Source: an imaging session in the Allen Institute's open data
# Inhibitory cells that favour the second look: ten somatostatin cells in mouse visual cortex

A sensory neuron is expected to answer a new picture strongly and its repeats less. Half of the inhibitory cells in this recording began the other way round. When the picture on the screen changed, they gave a modest response. When the same picture came again three quarters of a second later, they gave nearly twice as much. The mouse had usually made its decision by then.

The mouse also supplied an experiment of its own. It worked for half an hour and then gave up, while the pictures kept coming. The cells kept their liking for the second flash, but the size of their responses rose and fell about fivefold with the pupil. Three cells followed other rules, and one of them fell silent after an eye movement of about two degrees.

## The cells and the experiment

Somatostatin (Sst) cells are one of the main classes of cortical inhibitory neuron. Other work has established their basic wiring. In the upper layers they collect excitation from nearby pyramidal cells and return inhibition, largely to pyramidal dendrites. They also inhibit other interneurons, including the VIP cells that inhibit them in turn. Their excitatory inputs facilitate, growing stronger during a train of spikes, so Sst inhibition tends to arrive late (Stachniak et al., 2023, J Neurosci).

Ten Sst cells were imaged with the calcium indicator GCaMP6f in the primary visual cortex of a five-month-old male mouse. They lay 275 µm deep, in about lower layer 2/3, in a field of roughly 350 by 400 µm. For an hour, one of eight natural pictures flashed for 250 ms every 750 ms. The picture repeated for a run of flashes and then changed, and a lick after the change earned water. About one flash in twenty was omitted. Five minutes of grey screen came before and after, and ten showings of a 30-second film ended the session. These pictures were the mouse's "novel" set, but it had already met them in six sessions.

The mouse worked impulsively for 30 minutes. It caught 40 of 65 changes, licked at 4 of 11 sham changes, and spoiled 311 trials by licking early. Early licks postpone the change, so one picture could repeat for well over a minute. Then the mouse stopped, sat almost motionless and ignored all 176 remaining changes.

A response here means the calcium rise to one flash, beyond what lingered from the previous flash, with the surrounding background glow removed. A cell's preferred pictures are those giving at least half its best response. Ranges in brackets are 95% intervals.

## Eight cells respond to flashes, each to a few pictures

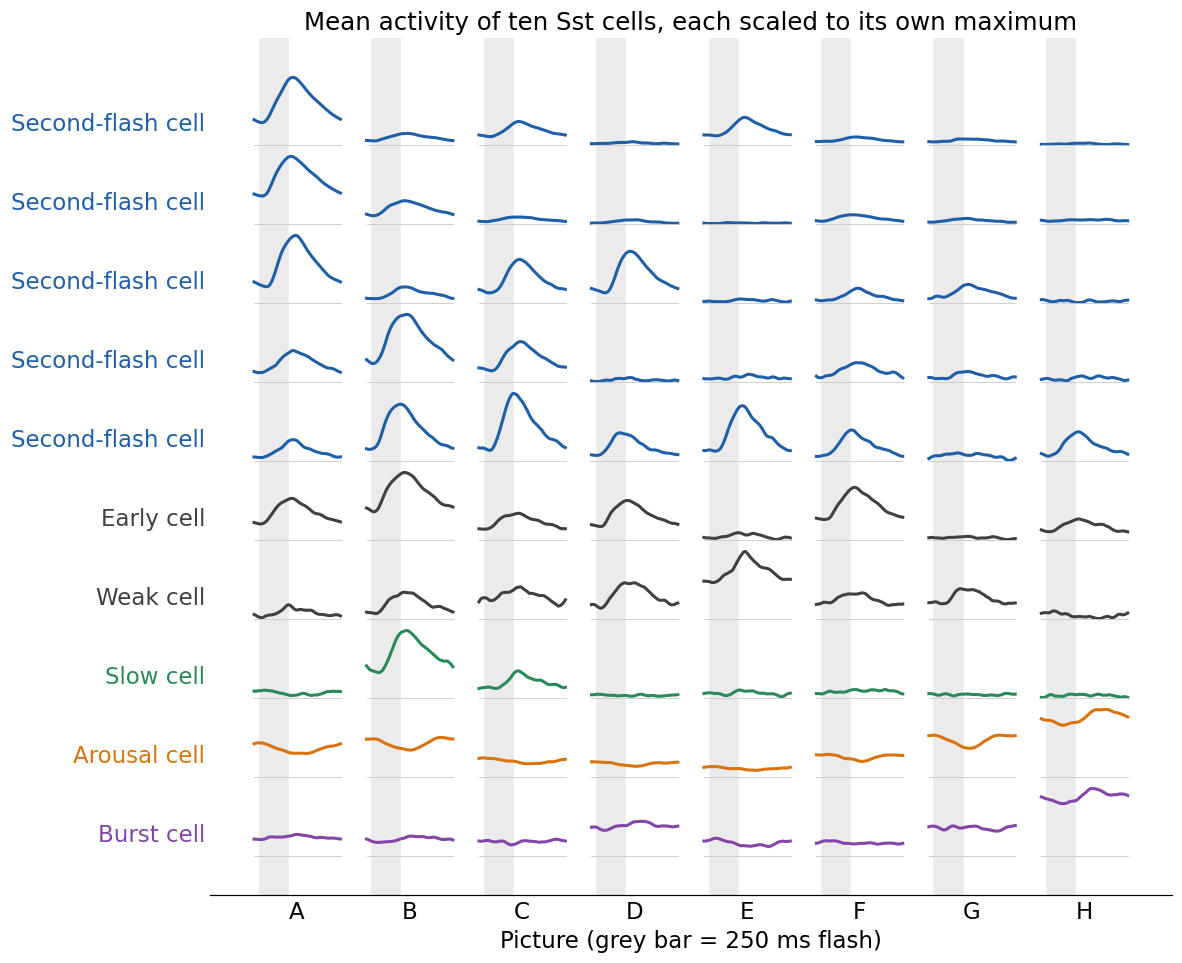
Each row above is one cell. The names describe behaviour explained below and are not established cell types.

Eight of the ten cells were excited by flashes. Their calcium reached half height 100 to 230 ms after the picture appeared and peaked at 260 to 330 ms. They were selective. A typical cell had two or three preferred pictures, and the two most strongly driven cells had only one. Six of the eight kept much the same preferences after the mouse stopped working, with correlations of 0.76 to 0.98 between the halves. One flash's response in these eight cells identified the picture 52% of the time in held-out runs, against 12.5% by chance.

The pictures therefore recruited very unequal amounts of Sst activity. Pictures A and B drove the cells to about 60% of their best response on average, and picture H to only 9%. The cells' preferences probably come from the particular pyramidal cells that each one samples, and from what falls in their patch of the visual field.

Moving scenes drove them too. Seven of the eight cells followed the film reliably, with correlations of 0.44 to 0.77 between repeats. In six, the film's best moment gave 1.3 to 5 times the peak produced by the best picture, judged on held-out repeats. These peaks lasted a second or more, so calcium had longer to build than during a flash. Only two cells gained more than twofold. The "weak cell" was one of them, so its weakness belonged to the flashed pictures.

## Five cells nearly double their response on the second flash

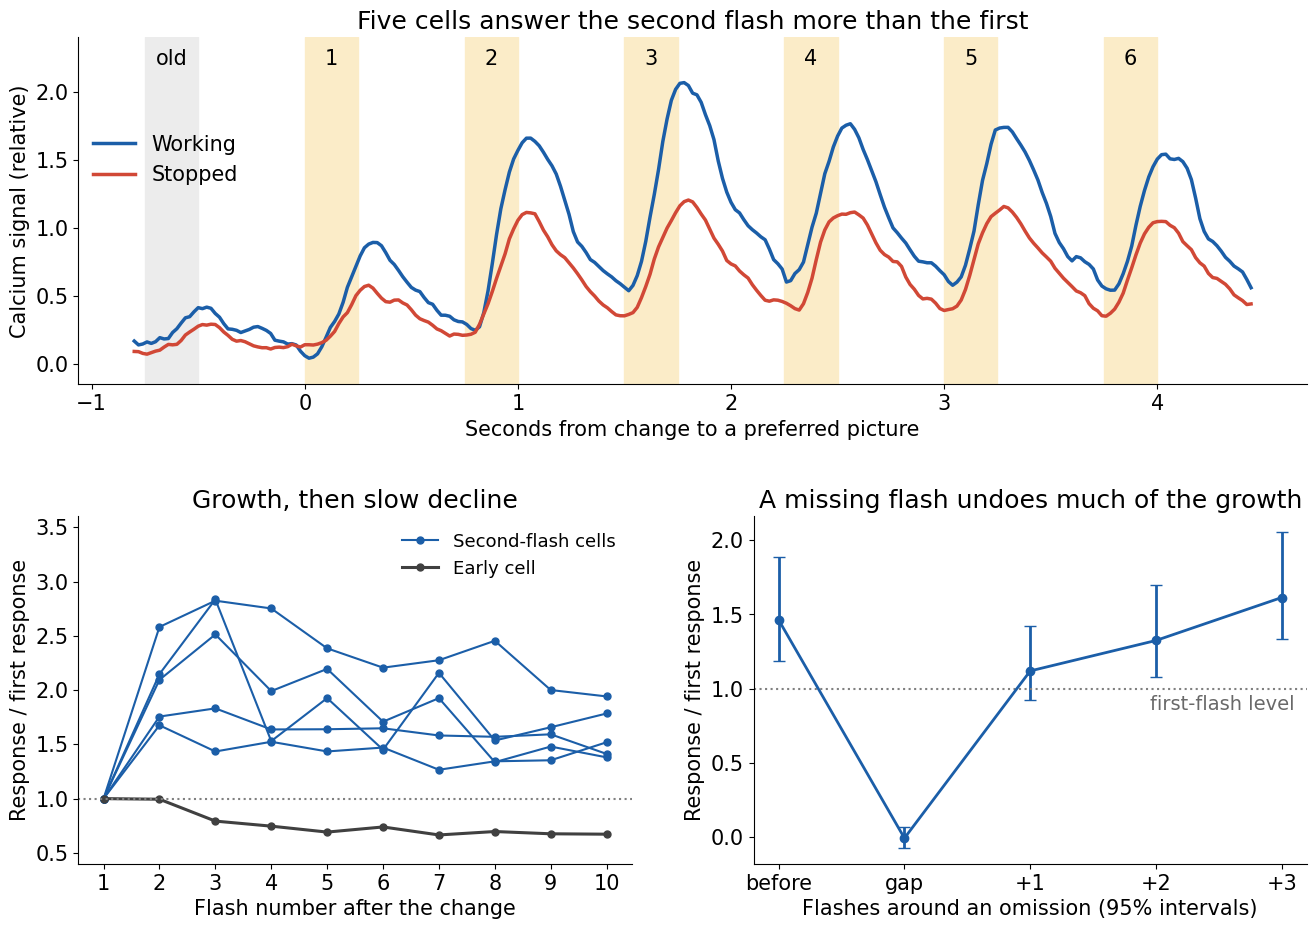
After a change to a preferred picture, five cells responded 1.7 to 2.6 times more to the second flash than to the first. Together they grew by a factor of 1.9 (1.7 to 2.2). These five were singled out for this behaviour, but all eight driven cells pooled still grew by 1.4 (1.3 to 1.6). The "early cell" was a clear exception. It answered the first two flashes equally and lost about a third of its response by the seventh. The remaining two were too weak at the start of a run to judge.

The growth did not need reward or action. It was 1.75-fold while the mouse worked, and 2.05-fold after it had stopped, with no licking and a still wheel. It also survived when the pupil was shrinking and when no saccade occurred.

Calcium indicators can exaggerate a second response that rides on calcium left from the first. Three broadly tuned cells offered a test, because the outgoing picture had often been driving them too. On those occasions their fluorescence was nearly identical before the first and second flashes of the new picture. The second response was still 1.6 times larger (1.4 to 2.0), although it more than doubled when the outgoing picture had not driven them. Recent activity in the cell was therefore not the whole explanation. Part of the growth required the same picture to come twice.

The growth soon gave way to ordinary adaptation. The five cells peaked around the second and third flashes and had lost about 30% by the tenth. By the end of a run their response was on average close to where it began. In the longest runs, two of the eight driven cells fell to 35–39% of their early level within about half a minute, while four lost only 9–26%.

This activity comes too late to announce the change. The median lick on successful trials came at 0.50 s, and the second flash began at 0.75 s. The cells identified the picture better on the second flash than on the first, 49% against 38%. First-flash responses were larger on hits than on misses, but most of that difference vanished once pupil, movement and time in the session were allowed for.

Facilitating synapses are the obvious candidate mechanism. A new picture activates a partly new set of pyramidal inputs, which would start weak and strengthen with use. However, the slice work cited above used pulses 20 to 100 ms apart, and here the trace must survive half a second of grey. Alternatively, the change may briefly excite VIP cells, which hold the Sst cells down for one flash. VIP cells are known to be driven by novel pictures in this task (Garrett et al., 2020, eLife). This recording cannot choose between the two.

## A missing flash brings no response and undoes much of the growth

None of the ten cells responded on average to the 206 omissions. The five second-flash cells gave 1% of a normal response in the gap, and their calcium simply decayed. VIP cells, by contrast, ramp up when a familiar picture fails to appear (Garrett et al., 2020).

The extra rest set the five cells back. Just before the gap, which usually fell well into a run, they were giving 1.5 times their response to the run's first flash. Just after it they gave 1.1 times (0.9 to 1.4), a fall to 78% (69 to 88%), and they had recovered by the third flash. When the gap came within the first ten flashes, they fell from 1.7 to 1.1. The size of the fall depends on allowing for lingering calcium, but on either reckoning the cells came back at about first-flash strength overall. Some of the gain did survive in the idle half.

Whatever strengthens the response therefore seems to outlast half a second of grey but to lose much of its effect within 1.25 s. That would suit a short-lived facilitation. It would also suit VIP activity that builds in the gap and holds the Sst cells down again.

The first flash of the session followed five minutes of grey. In the four second-flash cells that responded to that picture, the next flash gave at least four times more. That is a single event, and the pupil was widening at the time.

## Response size follows the pupil more than the task

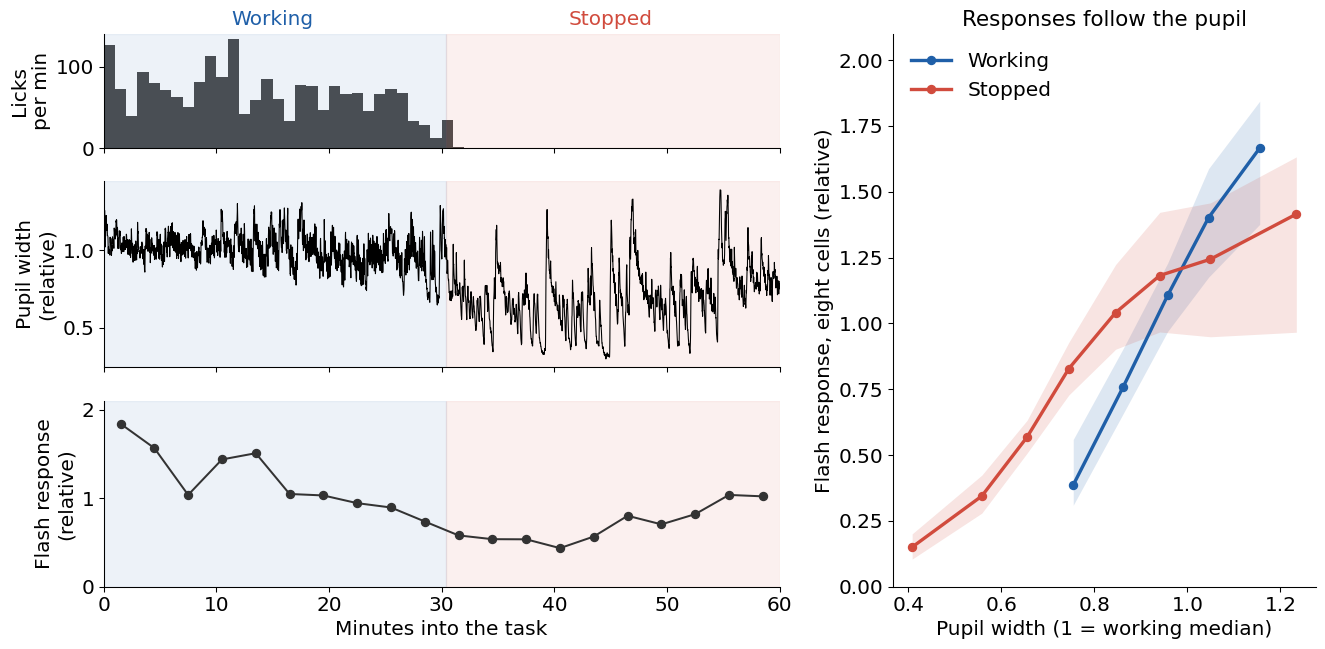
When the mouse gave up, its median pupil width fell by 30%. The pupil then swung slowly between very narrow and fully wide, as in an animal drifting in and out of drowsiness. The eight driven cells fell to 58% (50 to 71%) of their working response.

That looks like an effect of engagement, but most of the cells recovered when the pupil opened. At equal pupil width, responses in the idle half were 1.03 times those in the working half (0.86 to 1.21), although single cells ranged from a third to double. Within the idle half, with the wheel still and no licking, responses in the widest quarter of pupil sizes were 5.5 times those in the narrowest quarter (4.0 to 7.2). Seven of the eight cells showed this dependence individually. Identification of the picture rose from 21% at the narrowest pupils to 58% at the widest. The eye also shifted by about 4 degrees between those extremes, but the pupil predicted held-out responses better than eye position or elapsed time did.

The pupil did not explain everything. At equal pupil width, brief wheel movements added about 36%. The cells also lost about 40% of their response between the first and last ten minutes of the working half, again at equal width. That may be habituation, or a decline in arousal that the pupil misses. Fading of the indicator or drift of the focus is unlikely to be the whole cause, because at equal width the responses were back to about 85% in the last quarter of an hour.

Locomotion is known to enlarge Sst responses to large stimuli (Dipoppa et al., 2018, Neuron). Here a large change in gain occurred with no locomotion. The likely causes are stronger pyramidal drive and neuromodulators such as acetylcholine and noradrenaline. Optics may contribute too, since the wider pupils in that comparison admitted about four times as much light. If arousal is the main cause, the result does not fit a simple scheme in which arousal excites VIP cells and thereby shuts Sst cells off.

## One cell builds up for half a minute and depends on where the eye points

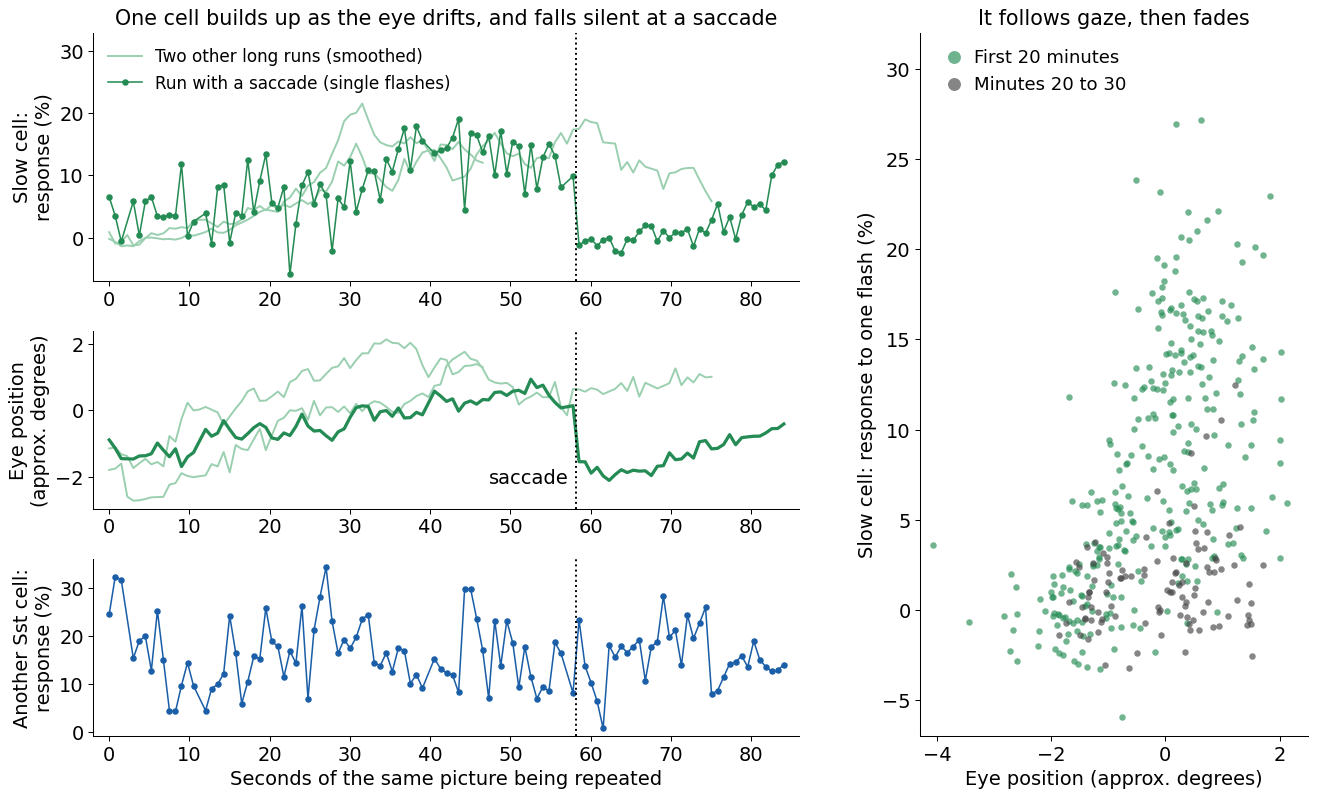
The "slow cell" barely answered its best picture at first. In all three long runs of that picture, its response climbed from 0–4% of resting fluorescence to 12–15% after 30 to 45 seconds. This looks like a slower version of the sensitisation reported in about a third of Sst cells (Heintz et al., 2022, Nat Commun).

But the eye was moving too. It made 48 detected saccades during the task, 40 of them in the same direction and typically of about 3.5 degrees, and it crept back over tens of seconds. During each of the three climbs it drifted by about 1 to 3 degrees in the same direction. These angles are rough estimates.

In one run, a saccade of about 2 degrees undid the drift. The cell had been responding at about 12%, and from the very next flash it gave nothing. The picture was the same, the pupil changed by 1%, and the brain shifted sideways by less than a micrometre. Other Sst cells went on responding. Over the next 25 seconds the eye crept back and the response returned.

Gaze may explain much of the climb. In the first 20 minutes, which held all three long runs, the cell gave about 11% with the eye in the favourable position and 1% with it a degree or two away. Over that period, eye position predicted about a quarter of its variation in held-out runs, and repetition alone predicted none. Repetition may still add something, since at the favourable position the few early flashes of a run gave about 6% and late ones 13%. In the next ten minutes, when runs were also shorter, the cell gave only 2% even at that position.

One guess is that this cell sits near threshold and depends on a few inputs that are sensitive to the exact position of an edge. The evidence is one faint cell and one decisive saccade. It does show that slow "adaptation" in a head-fixed mouse can be entangled with slow movement of the eye.

## Two cells are most active when the picture is least effective

The "arousal cell" produced the largest signals in the field, up to about 200% above rest, yet flashes did not drive it in the usual way. Its calcium fell by about a quarter with each flash, reaching a low at 330 ms, and climbed again in the grey interval. It averaged 30% above rest when the pupil was at its widest and 2% when the pupil was narrow. It was nearly as active when a wide pupil came without wheel movement. Its activity rose after 36 of the 40 same-direction saccades, which themselves came with dilation and fidgeting.

This cell was active for 58% of the opening grey screen, 9% of the task, 5% of the closing grey screen and none of the film. Grey alone was therefore not enough to drive it, but low arousal does not fully explain its silence in the film. The pupil was wide for about half a minute of the film, and the cell had been active for 41% of comparable time on the grey screen just before. Arousal seems to excite it and visual contrast to inhibit it, although a response to the picture's disappearance could also shape its rhythm.

The "burst cell" had no consistent response to flashes and little relation to the pupil. It produced occasional bursts lasting seconds, filling under 3% of the task. Both cells were about three times more active during picture H than during the others, the arousal cell mainly while the mouse worked, and this preference survived allowing for the pupil. Picture H was the one that least excited the other eight cells.

Both may be released when the surrounding network is weakly driven. Direct inhibition from the other Sst cells is not supported, because their moment-to-moment correlations with those cells were near zero or slightly positive. Molecular subtypes of interneuron differ in how they follow brain state (Bugeon et al., 2022, Nature), so these two may be different kinds of cell. Their identity was not measured.

## Close neighbours need not behave alike

The eight driven cells lay 46 to 360 µm apart. Their picture preferences correlated by 0.26 on average for pairs closer than 150 µm and by 0.20 for more distant pairs. Nearer cells tended to be more alike for both pictures and film, but neither trend was reliable with so few cells. Their flash-to-flash fluctuations correlated by 0.21, and about half of that was shared dependence on pupil, movement and time.

The two most strongly driven cells were 168 µm apart, favoured the same picture, and correlated by 0.71 through the task. One of them overlapped the burst cell in the image, with centres 7 µm apart, yet that pair correlated by only 0.09. Separating overlapping signals can lower a correlation, but the two also preferred different pictures. Shared inputs probably matter more than proximity at this scale.

## What this suggests about the circuit

In this one mouse, most Sst cells carried a signal that was specific to the picture and scaled with the pupil. In half of the cells it was strongest just after a picture first repeated, and one missed flash removed much of that gain. If their calcium reflects their output, pyramidal dendrites receive relatively light inhibition from them when a scene first appears and heavier inhibition when it promptly recurs. That could let a change through and then help to quieten its repeats. This is a hypothesis, since no pyramidal or VIP cells were recorded.

Other work makes it plausible. Sst cells in layer 4 become more active as a grating grows familiar over days, and the cortical signature of familiarity appears only from the second presentation in a block (Hayden et al., 2021, J Neurosci). Whether six earlier sessions taught these cells to favour the second flash, or whether they always did, would take a recording of the same cells on the first day.

